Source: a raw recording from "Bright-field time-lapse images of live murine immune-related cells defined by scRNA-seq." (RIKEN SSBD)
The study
The depositors filmed single live mouse cells without labels, isolated each with an automated cell picker, and assigned its type by single-cell RNA sequencing. One set covers three cell lines (T cell, leukemia, hematopoietic progenitor), the other primary blood mononuclear cells (CD4+ T, CD8+ T and B cells).

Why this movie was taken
It is one recording of many, made to pair a cell's bright-field images with its sequencing-defined type; it was not chosen for any event. It shows one cell typed as T cell line; the three lines were apparently imaged as a mixture (inferred from the file name). Single panel, greyscale transmitted light, one focal plane, Nikon Ti2-E, 20x objective. There is no fluorescent reporter; brightness is optical contrast and depends on focus. 30 frames, 1 min apart, 0 to 29 min. The field is 32 x 32 µm, enlarged 4x from 100 x 100 px (0.08 µm per pixel as shown), so fine detail is limited. Contrast is fixed; no frames were dropped or averaged. The crop appears re-centred on the cell, so travel cannot be read. No treatment is recorded; medium, temperature and substrate are unknown.

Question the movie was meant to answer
What do this cell's outline, size, surface and internal texture look like over 29 min, and do any of them change?

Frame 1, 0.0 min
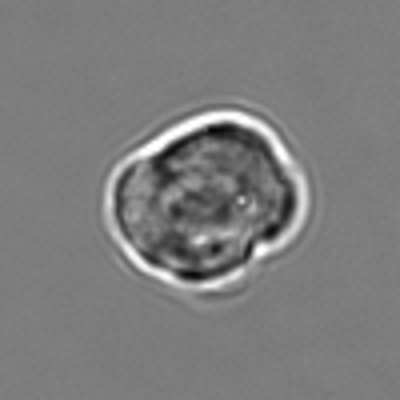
This is a single mouse cell from a T cell line, lying alone in its field. In lymphoid cells a large nucleus usually fills most of the volume, leaving a thin cytoplasm with mitochondria, vesicles and lipid droplets. Under the membrane, a contractile actin-myosin cortex sets the shape: even tension rounds the cell, while local weakening, contraction or actin assembly makes bulges, clefts or protrusions. In blebbing cells of other kinds, a bleb expands for about 10-30 s and is drawn back over 1-2 min (PMC4632591), so one frame per minute should catch slow shape changes and retractions but miss how a fast bleb starts. Nothing is being stimulated, as far as is recorded; the recording asks how stable this cell's form is at rest, to be paired with its sequencing-defined identity.

At the start the cell is about 15-16 by 13-14 µm, large enough to suit a proliferating line rather than a small resting lymphocyte. Its boundary is continuous and its interior richly textured, which favours an intact cell. Its cortex is not evenly tensioned: one side carries a broad lobe set off by a shallow shoulder, and a sharp notch cuts in on the opposite side, probably between two bulges. A faint crescent just outside the margin beside the notch could be thin membrane out of focus. A small refractile spot could be a droplet or vesicle. The nuclear border cannot be traced, and a single frame cannot tell active remodelling from a fixed shape.

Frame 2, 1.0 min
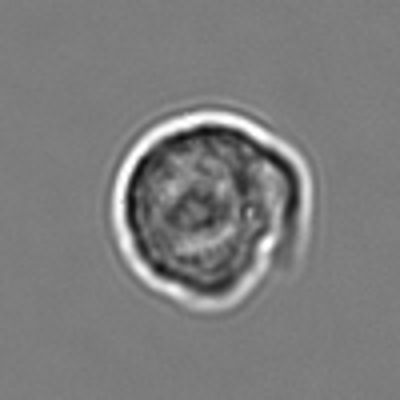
The cell is actively remodelling its cortex: within one minute the broad lobe and its shoulder have been absorbed into a smooth, round contour, while the opposite side beside the notch has pushed outward. The notch and the refractile spot keep roughly their places relative to each other, so simple rotation is unlikely to explain this, although some rolling remains possible. Probably actomyosin tension rose, or the cortex re-formed, under the old lobe, and cytoplasm shifted elsewhere.

Next to the notch, the new bulge now ends in a faint, tapering flap that overhangs the cleft. Its weak contrast suggests a thin sheet holding little organelle-rich cytoplasm, as in an actin-driven lamella or ruffle, though a bleb partly out of focus could look similar. The cell's body also bulges on the other side of the notch, which persists as a constricted site between the two. The boundary stays continuous and the interior textured, so the earlier shape was transient and the cell still looks intact.

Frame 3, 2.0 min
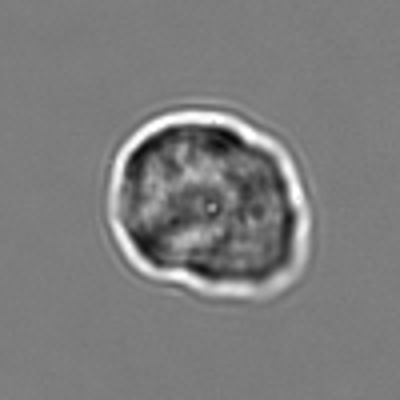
The cell has filled in its cleft and turned the overhanging flap into part of a broad, full-bodied lobe. The sharp notch is gone, and the tapering sheet is replaced by a continuous, strongly contrasted edge enclosing textured cytoplasm. Probably cytoplasm flowed into the bulge as the cortex beside the notch relaxed, although the flap could instead have folded over the cleft and hidden it.

Two shallow indentations on opposite sides now separate this lobe from the main body. They could mark a weak ring of cortical contraction, but they may simply be where two regions of different curvature meet.

A refractile spot now lies over the cell's centre, about 3 µm inward of where the earlier one was. It may be the same droplet or vesicle carried by cytoplasmic movement. It may also be a second one, because a small dark granule sits within about 1 µm of the old place and could be the first spot seen at another focus. A pale band in the main body stays roughly in place, which argues against whole-cell rolling, though partial rolling remains possible. The boundary is still closed, so this is remodelling of an intact cell.

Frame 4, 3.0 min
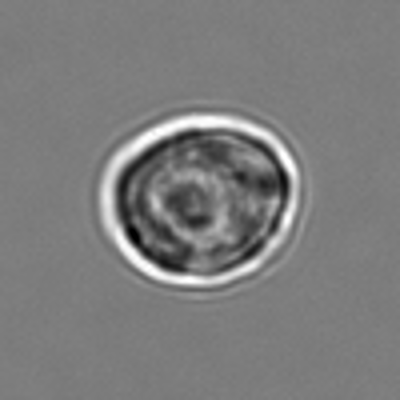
The cell has pulled its lobe back into a compact, smooth oval. Both indentations that set the lobe off are gone, so if a contractile ring was there it relaxed rather than tightened. The simplest reading is that cortical tension has evened out around the cell, driving cytoplasm from the lobe back into the body. The outline also covers roughly a tenth less area. At constant volume this would mean the cell became taller or tipped over, and one focal plane cannot distinguish real volume loss from these.

The interior has rearranged as well: a pale ring about 6 µm across now surrounds a darker core, and the refractile spot is no longer visible. The core could be part of the nucleus or a nucleolus, but a rounder cell also acts as a stronger lens and can create such concentric patterns. With so few internal landmarks preserved, rolling or a focus shift is now more plausible than earlier notes suggested. The closed, sharp boundary still indicates an intact cell.

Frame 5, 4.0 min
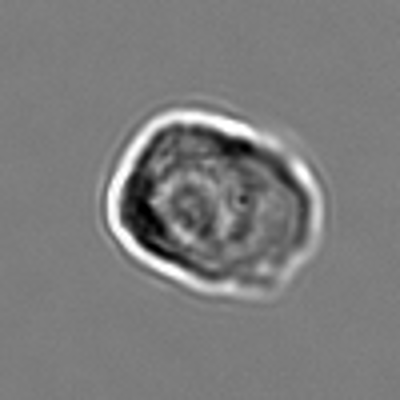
The cell has broken its even rounding within a minute, pushing a broad lobe out on one side and stretching to about 17 µm. The cortex has probably weakened there, or actin is pushing it outward, while tension elsewhere drives cytoplasm in. The lobe's fill is smoother and paler than the main body, so it may hold few organelles. Dark material is now crowded at the opposite end, which could be displaced organelles or simply a thicker part of the cell.

A shoulder and a small new notch flank the lobe. Beside the notch, a low-contrast tip projects, either a thin ruffle or a bleb out of focus.

The outline has regained roughly the tenth it lost, making lasting volume loss unlikely. The pale ring and its dark core have kept their size and place in the main body despite this reshaping. That favours a real structure, perhaps nuclear, over a lens effect, and weakens the case for whole-cell rolling in this interval.

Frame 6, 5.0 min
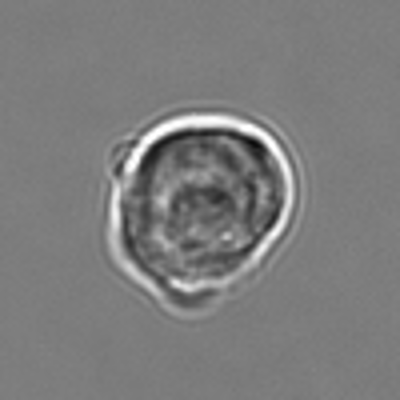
The cell has taken back its broad lobe and rounded its main body to about 14 µm, while forming two smaller protrusions elsewhere. So its cortex is again tightening over most of the surface while giving way locally, now over smaller areas.

At one end, a smooth cap about 5 µm wide stands roughly 2 µm beyond a bright inner edge that continues the body's contour. Its clear fill suggests a bleb, with membrane lifted off the cortex and cytosol entering ahead of organelles, but a thin actin-driven ruffle would look similar. The second, on another side, is a faint bud about 3 µm long; it could be a small bleb, a ruffle or an adhering vesicle.

The dark material crowded at one end has spread into a thinner rim, and the core inside the pale ring has widened. This weakens the earlier inference that the ring is a fixed nuclear structure; rolling or lensing could contribute. A refractile spot inside may be the earlier one, but continuity is unproven.

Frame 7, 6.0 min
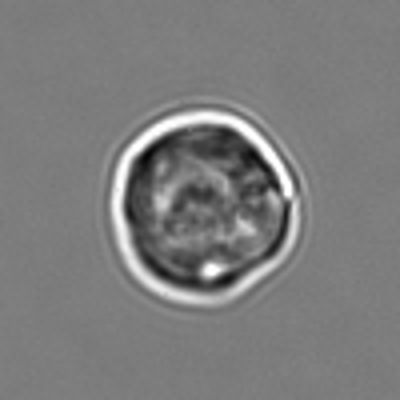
The cell has resolved both protrusions of the previous minute and opened a new, shallow bulge on another side, so the weak part of its cortex keeps moving around the perimeter. The capped end is now full and rounded, with no inner edge between body and cap. This fits a bleb whose membrane has regained a cortex while cytoplasm filled in behind it, though a ruffle merging with the body would look alike. The small bud is no longer visible; it may have retracted, detached or left the focal plane.

The new bulge, about 6 to 7 µm wide, pushes out only about 1 µm. An abrupt step in the outline marks one end and a shallow dip the other, and its paler fill suggests few organelles.

A bright spot about 2 µm across lies near the former cap's base. It could be the earlier droplet about 3 µm further on, another vesicle, or a membrane fold left by the cap. The pale flank and dark core stay roughly in place, arguing against much rolling in this interval.

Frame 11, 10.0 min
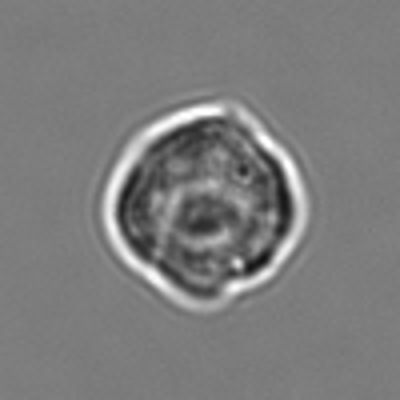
The cell cycles once more from even tension to local yielding. It rounds to about 14.5 µm by 7 min, and its outline then covers about a seventh less area than a minute before. It recovers that area by 9 min, so the change is better explained by a taller, more compact cell than by lost volume. At 8 min one flank pushes out a blunt point about 2 µm high beside a concavity. A minute later the point is gone, and a faint sheet lies along that flank from the point's former place toward the adjacent end, where the sharp edge fades. By 10 min strongly contrasted edges have largely replaced it, leaving an angular cell about 16 µm across with shallow dents and a small notch. Probably actin pushed out a ruffle that folded back or filled with cytoplasm; a bleb regaining its cortex would look similar.

The dark core stays central; the pale ring is patchy at 7 min and clear, about 6 µm wide, from 8 to 10 min. This favours a real, perhaps nuclear, structure and argues against much rolling. The bright spot persists, drifting about 2 µm along the margin, so it is probably a droplet or vesicle; the earlier membrane-fold reading is less likely. A small granule shifts about 1.4 µm and reverses contrast in the last minute, suggesting it moved vertically or focus shifted.

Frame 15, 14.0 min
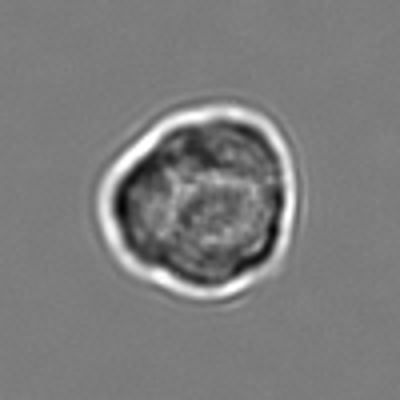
The cell keeps yielding and re-tightening its cortex, now with a protrusion that leaves the focal plane. At 11 min a faint wedge appears at one end and a notch cuts the adjacent flank. By 12 min the wedge has become a hazy apron about 6 µm wide reaching 2-3 µm out, interrupting the sharp edge, while the far side stays crisp. Probably a ruffle or bleb had pushed out above or below focus. Rupture is unlikely, because by 13 min the cell has a smooth closed contour and no obvious size loss. A minute later it is lobed again, with shallow dents on several sides.

The marginal bright spot stretches into a streak at 12 min and then becomes diffuse, so the droplet reading is less secure and a membrane fold is again possible. The small granule that had turned dark is still dark at 11 min and cannot be picked out at 12 min. At 13 min a refractile granule lies about 1 µm from that place, at the edge of the core; it is probably the same vesicle back at another depth, though a second one is possible. The interior as a whole matches poorly between 12 and 13 min, so a focus change or some rolling is likely in that minute. The pale ring stays broadly central, but its core loses contrast and turns finely mottled, so the darkness probably depends on focus or overlying material.

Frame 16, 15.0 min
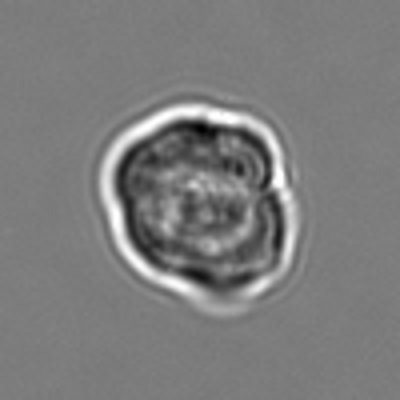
The cell has moved the sites where its cortex yields and pulls in again, smoothing the dents of a minute ago while cutting one sharp cleft and raising a new cap. The cleft notches one flank where only a small pale spot and slight dip lay before, and rounded lobes now meet across it. This could be a local line of cortical contraction, or a crease where one lobe pushed over its neighbour.

At one end, between the two former dents, a faint, smooth cap about 4 µm wide stands out by 1-2 µm, and the strongly contrasted edge fades beneath it. Probably a bleb or ruffle is pushing out partly above or below focus, like the apron at 12 min.

The pale ring stays central at about 7 µm, so the surface is reshaping around a fairly stable interior. Its core is now broken into light and dark patches, and the curved bands in the lobe beside the cleft are probably diffraction fringes rather than organelles. The closed boundary and unchanged overall size indicate an intact cell.

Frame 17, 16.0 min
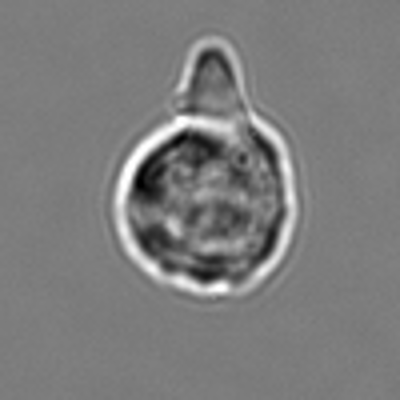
The cell has concentrated its yielding at one site, pushing out a finger-like protrusion about 6 µm long and 4-5 µm wide at its base within a minute. Only a small step in the outline lay there before, opposite the earlier cap. The body meanwhile rounds to about 14.5 µm, the cleft disappears, and the cap is drawn back to a few small dents. Probably the cortex tightened over most of the surface and pressure drove cytosol through a weak spot.

The protrusion's smooth, pale fill suggests few organelles, and the body's bright margin persists across much of its base, fading at one side. That fits a large bleb filling through a gap in the old cortex, though overlap in depth could look similar. An actin-driven pseudopod remains possible, since either could grow this fast. A small bump at the base may be a second bleb or a fold.

Patches in the core and a nearby granule roughly keep their places, arguing against much rolling.

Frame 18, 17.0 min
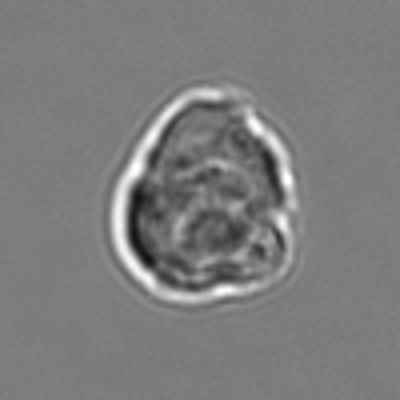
The cell has taken its finger-like protrusion back into the body within a minute. The whole cell has shortened by about 3 µm, from 20 to 17 µm, while the finger's base has broadened, making one blunt, cone-shaped lobe on a cell about 17 by 15 µm. The strong margin that crossed the finger's base is gone, and cytoplasm with faint texture now runs into the lobe. Probably the old cortex there broke down or was pushed aside as a new one assembled and contracted under the bleb membrane; an actin-driven pseudopod widening at its base would look similar.

A thin pale arc, about 3-4 µm deeper than the former base, could be a displaced remnant of that boundary, a membrane fold or a nuclear edge.

Meanwhile the opposite half yields elsewhere: a sharp notch sets off a new bulge about 3-4 µm wide with a dark granule inside. The pale ring and darker core are clear again in roughly the same place, but finer internal detail matches the previous minute poorly, so the cytoplasm has been rearranged and partial rolling or a focus shift cannot be excluded. The outline shows only a small gap in contrast near the tip, and overall area is roughly kept, which argues against rupture.

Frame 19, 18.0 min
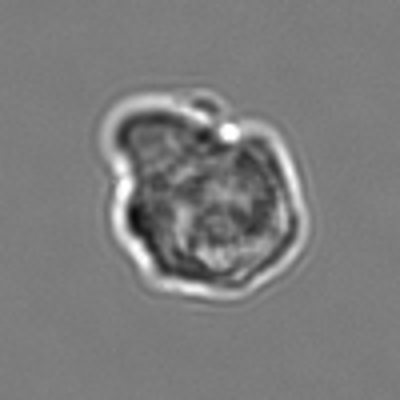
The cell has split its blunt, cone-shaped lobe with a new cleft instead of simply drawing it back. The cleft opens near the gap in contrast seen at the tip a minute ago, leaving a rounded lobe about 7 µm wide on one side and a lower shoulder on the other. The lobe's outer flank now curves inward, so the cortex has probably contracted at its base and in the cleft, though one lobe folding over the other would look similar.

A very bright spot about 1.5 µm across sits in the cleft. It could be a droplet or vesicle, but its sudden appearance there fits a tight membrane fold focusing light just as well. Beside it, a bud about 2-3 µm wide stands outside the lobe's strong margin, probably a small bleb or ruffle.

The opposite half has smoothed away its notch, and the granule in that bulge is no longer distinct. One side of the pale ring persists, but the core is mottled and the deep arc has broken up, so partial rolling or a focus shift may contribute. The closed outline still suggests an intact cell.

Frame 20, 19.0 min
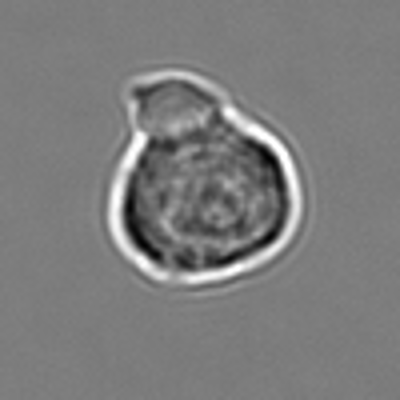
The cell has closed its cleft and tightened the main body into a smooth round about 15 µm wide, while the same end now carries a single pale cap. The even contour suggests that cortical tension has levelled out over most of the surface, pressing cytoplasm from the old lobe back into the body.

The cap is about 7 µm wide and stands about 4 µm out. The body's strong margin breaks off at both sides of its base, where only a weaker pale band runs across, and coarse texture largely stops there, so the cap is probably thinner and poor in organelles. It could be a bleb that grew from the small bud or a remnant of the lobe. Its pointed corner, however, fits an actin-supported ruffle or wrinkled, retracting membrane better than a freely inflating bleb.

The very bright spot vanished with the cleft, favouring a focusing membrane fold over a droplet. Several faint concentric bands now surround the core, so lensing by the rounder body may contribute to the supposed nuclear ring.

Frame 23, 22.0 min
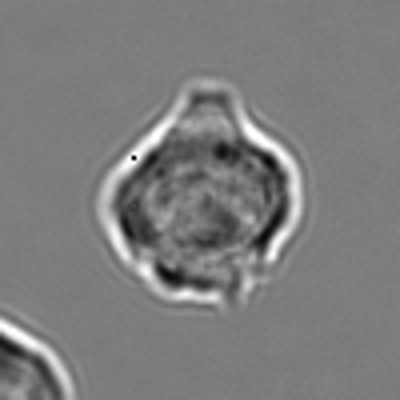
The cell pulls its cap back in, holds a nearly round form for two minutes, then pushes out again at about the same end. By 20 min the cap has shrunk to a low bump on a 15 µm body, consistent with a re-formed cortex contracting under its membrane. The outline also covers about a sixth less area than a minute before, as it did when the cell rounded at 7 min, and most of this returns by 21-22 min; a taller, more compact cell explains that better than lost volume. At 21 min only a faint bud about 1 µm high stands out. A minute later a blunt, tapering protrusion reaches 4-5 µm. Its flanks continue the body's margin, and only a weak pale band crosses its base. Its fill is smooth and pale, and the body's coarse texture stops at that base, so cytosol has probably entered ahead of organelles, as in a young bleb; actin-driven extension remains possible. Yielding at this end since 16 min hints at a persistent weak or polarised region. The interior is hard to match from 19 to 22 min, however, so rolling could have brought different cortex to the same side.

Roughly opposite, the margin breaks into ragged pieces over about 3-4 µm. Folded or ruffling membrane out of focus is likelier than rupture, since size and texture persist, but this frame cannot exclude rupture.

The ring blurred at 21 min although the cell was still rounded, so neither a fixed nuclear border nor lensing by rounding alone explains it well. A neighbour now lies about 9 µm away, without contact.

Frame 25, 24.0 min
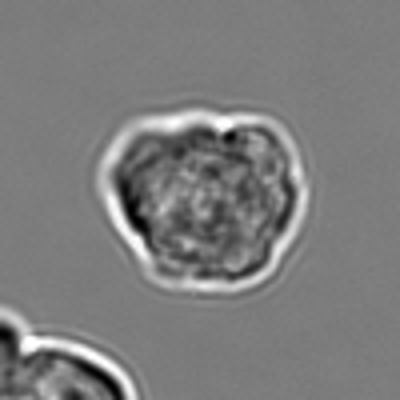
The cell takes back its tapering protrusion within a minute, and by 23 min that end is a flat edge running into a blunt shoulder. Probably a re-formed cortex contracted there and sent cytoplasm back into the body or sideways into the shoulder, which is paler and may be poor in organelles.

The ragged margin becomes a sharp cleft at 23 min with a pointed lip beneath it, inside a continuous edge. By 24 min only a shallow concavity remains. This makes the rupture left open at 22 min unlikely and supports folding or ruffling membrane.

A small new notch then cuts the retracted end, perhaps through local contraction or folding. A dark granule at the former protrusion's base stays within about 1-2 µm, arguing against much rolling, while the core breaks into fine mottling and the ring becomes hard to trace. The neighbour now shows a cleft too, so such remodelling may not be unique to this cell; the two still do not touch.

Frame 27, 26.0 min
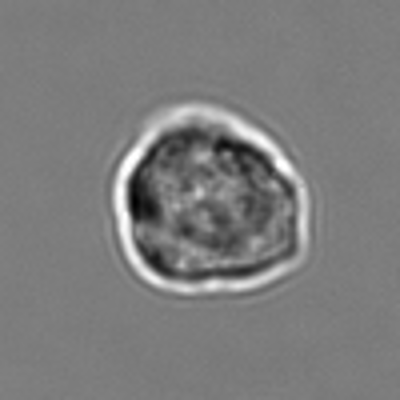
The cell draws one lobe in while neighbouring cortex yields, then smooths most of its outline. By 25 min the lobe beside the notch at the retracted end has flattened, its margin uneven with two bright spots, and a pointed corner about 1-2 µm high stands out near the former concavity. Probably the cortex contracted across the lobe and shifted cytoplasm aside; the corner could be a small ruffle or a crease between tensed regions.

By 26 min the flank has become a nearly straight, continuous edge, the corner is blunter, and the cell measures about 16-17 by 14 µm, longest through that corner. At the retracted end the margin has turned soft and double, suggesting a ruffle or shallow bleb out of focus. Dark material thickens along another flank, through organelle displacement or greater depth there.

The core stays mottled without a clear ring. The neighbour came within about 5 µm at 25 min, then left the field by 26 min; no contact is seen, and re-centring hides which cell moved.

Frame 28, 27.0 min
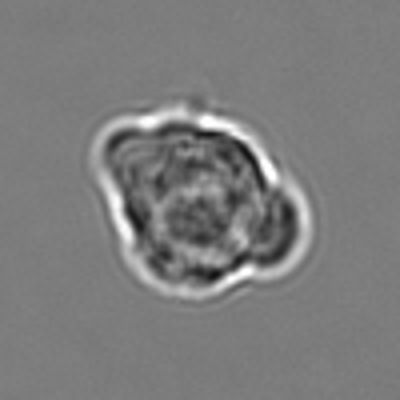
The cell breaks its compact form by pushing out at two opposite ends, so within a minute it stretches from about 16.5 to 18.5 µm. Its widest part stays about 14 µm, so the ends have grown out without the whole waist being squeezed. The larger lobe, about 7 µm wide and 3 µm high, forms where the flank was nearly straight. Clefts on both sides pinch its base, suggesting local cortical contraction, with pressure driving cytoplasm through a yielding region between them. A bleb is likely, but an actin-supported lobe would look similar. The opposite lobe is blunter and blends into the body; curved bands in both are probably diffraction fringes.

The soft, double margin sharpens into a scalloped edge, leaving a faint bump about 1 µm wide outside it, perhaps a small bleb or ruffle remnant. Dark material along one flank thins, fitting organelle redistribution or a change in depth.

The pale ring and a mottled core about 5 µm wide reappear in this elongated cell. This supports a real, perhaps nuclear, structure whose visibility varies with focus, and weakens lensing by rounding as its cause.

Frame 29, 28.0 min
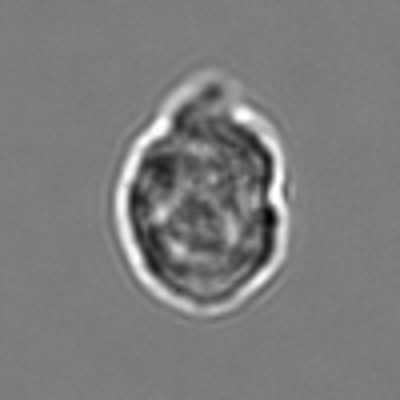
The cell takes back both opposite lobes and pushes out at a new site between them within a minute, so its long axis turns while its length stays near 19 µm. Cortical tension has probably levelled out over the body, now a smooth oval about 14 µm wide, driving cytoplasm toward the weakest stretch.

That stretch is the scalloped edge where the faint bump stood, so the bump was probably an early stage of this protrusion rather than a ruffle remnant. The protrusion is about 6 µm wide at its base and 4 µm high. No strong margin crosses its base, and a dark granule or small fold lies near its tip, so cytoplasm seems to run into it. A bleb or an actin-driven lobe would both fit; the fading edge beside the tip suggests membrane out of focus.

The larger lobe survives only as a low bulge beside a small notch near its former cleft. The core stays in place although its ring is now patchy, arguing against whole-cell rotation.

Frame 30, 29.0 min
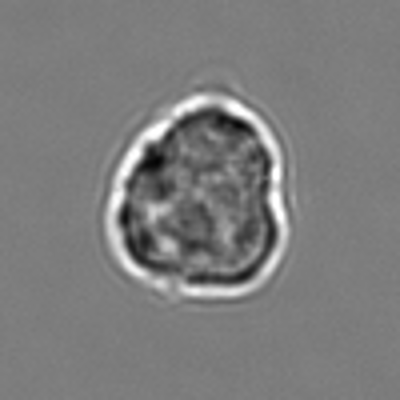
The cell takes its newest protrusion back within a minute. It shortens from about 19 to 17 µm and widens by about 1 µm to 14.5 µm, leaving a blunt end bounded by a strong, continuous margin. Probably a re-formed cortex contracted there and pushed cytoplasm into the body. The granule near the tip is no longer distinct, and a faint arc beyond this end could be residual out-of-focus membrane or a diffraction fringe.

The opposite end flattens and the flank beside it swells, consistent with redistributed cytoplasm. The small notch widens into a shallow concavity, so its narrow constriction has eased. A new gap in the margin with a tiny bump may be an early bleb or a fold. The core and two nearby pale spots shift by less than about 1 µm, again arguing against whole-cell rolling.

Over 29 min, outline and surface changed almost every minute, yet overall size showed no sustained trend and the cell still looks intact. Whether blebbing or actin-driven extension dominates remains unresolved.

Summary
This T cell line cell appears to redistribute tension in its actin-myosin cortex continually. Where the cortex yields or actin pushes, cytoplasm enters a lobe; when a cortex re-forms and contracts, the lobe is probably drawn back. Most lobes lasted only one to three minutes, which fits the bleb cycle known from other cells (about 10-30 s to expand, 1-2 min to retract, PMC4632591) but does not prove it. From 0 to 3 min the cell absorbed one lobe, built another beside a notch and rounded up. From 4 to 15 min, lobes, caps and clefts appeared at changing sites. At 16 min it pushed out a 6 µm finger, which broadened at 17 min, split at 18 and shrank to a low bump by 20. The same side extended again at 22 and 28 min, retracting within a minute each time; two other, opposite lobes came and went at 27-28 min. The ragged margin at 22 min became a continuous edge by 23, making rupture unlikely. Bleb pressure and actin-driven extension could both explain these shapes; the movie does not separate them.

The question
The movie answers partly: clearly for outline and surface, less so for size and interior. The outline alternates between near-round (3, 7, 20-21 min) and lobed, notched or extended (0, 4, 16, 22, 27-28 min), changing almost every minute. The surface is smooth in places, with caps, clefts and ragged edges elsewhere (5, 16, 18, 22 min). The body stays about 14-16 µm across, with protrusions lengthening it to about 19-20 µm. Projected area shows no sustained trend but swings between about 155 and 195 µm², lowest when the cell rounds at 7 and 20 min and recovering within two minutes; this suggests changes in height rather than volume, which one focal plane cannot give. Internal texture is granular throughout, often with a pale ring around a darker core, whose visibility changes with focus or depth. This cell is livelier than three other cells of the same type in the dataset, none of which raised a lobe of comparable height; one leukemia cell was about as active. With so few cells, this says nothing firm about the type.

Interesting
1. The finger at 16 min, the cap at 19 and the protrusion at 22 are pale, and the body's coarse texture stops at their base, strongly marked only at 16. The lobe at 28 min has texture running into it. The cell may make both blebs and actin-driven protrusions, or these may be stages of one process. Confidence is low to moderate. Test with membrane and F-actin markers at one frame per second, plus myosin II inhibition. Arp2/3 loss is a less clean test, because lowering Arp3 makes T cells bleb (PMC7028084).

2. From 16 min one side yields repeatedly, its protrusions at 16, 18, 19, 22 and 28 min lying within about 50° of each other, after earlier sites had wandered. This could mark developing polarity, a persistently weak cortex, or stress from imaging. The recurrence in direction is fairly secure. Whether it is the same patch of cortex is not, because the interior cannot be matched from 19 to 22 min and the cell may have rolled. Track myosin, ERM proteins and the centrosome, vary the light dose, and add annexin V to check for early apoptosis.

3. The internal pattern keeps its place from one minute to the next in most intervals while the surface remodels, most clearly from 8 to 12 and 28 to 29 min, so the nucleus may be mechanically buffered from cortical change. The match is lost at 2-3, 4-5, 12-13 and 19-22 min, and detail rarely survives beyond about three minutes. Confidence is low, because lensing, focus and rolling affect the ring. Test with a nuclear dye and z-stacks.

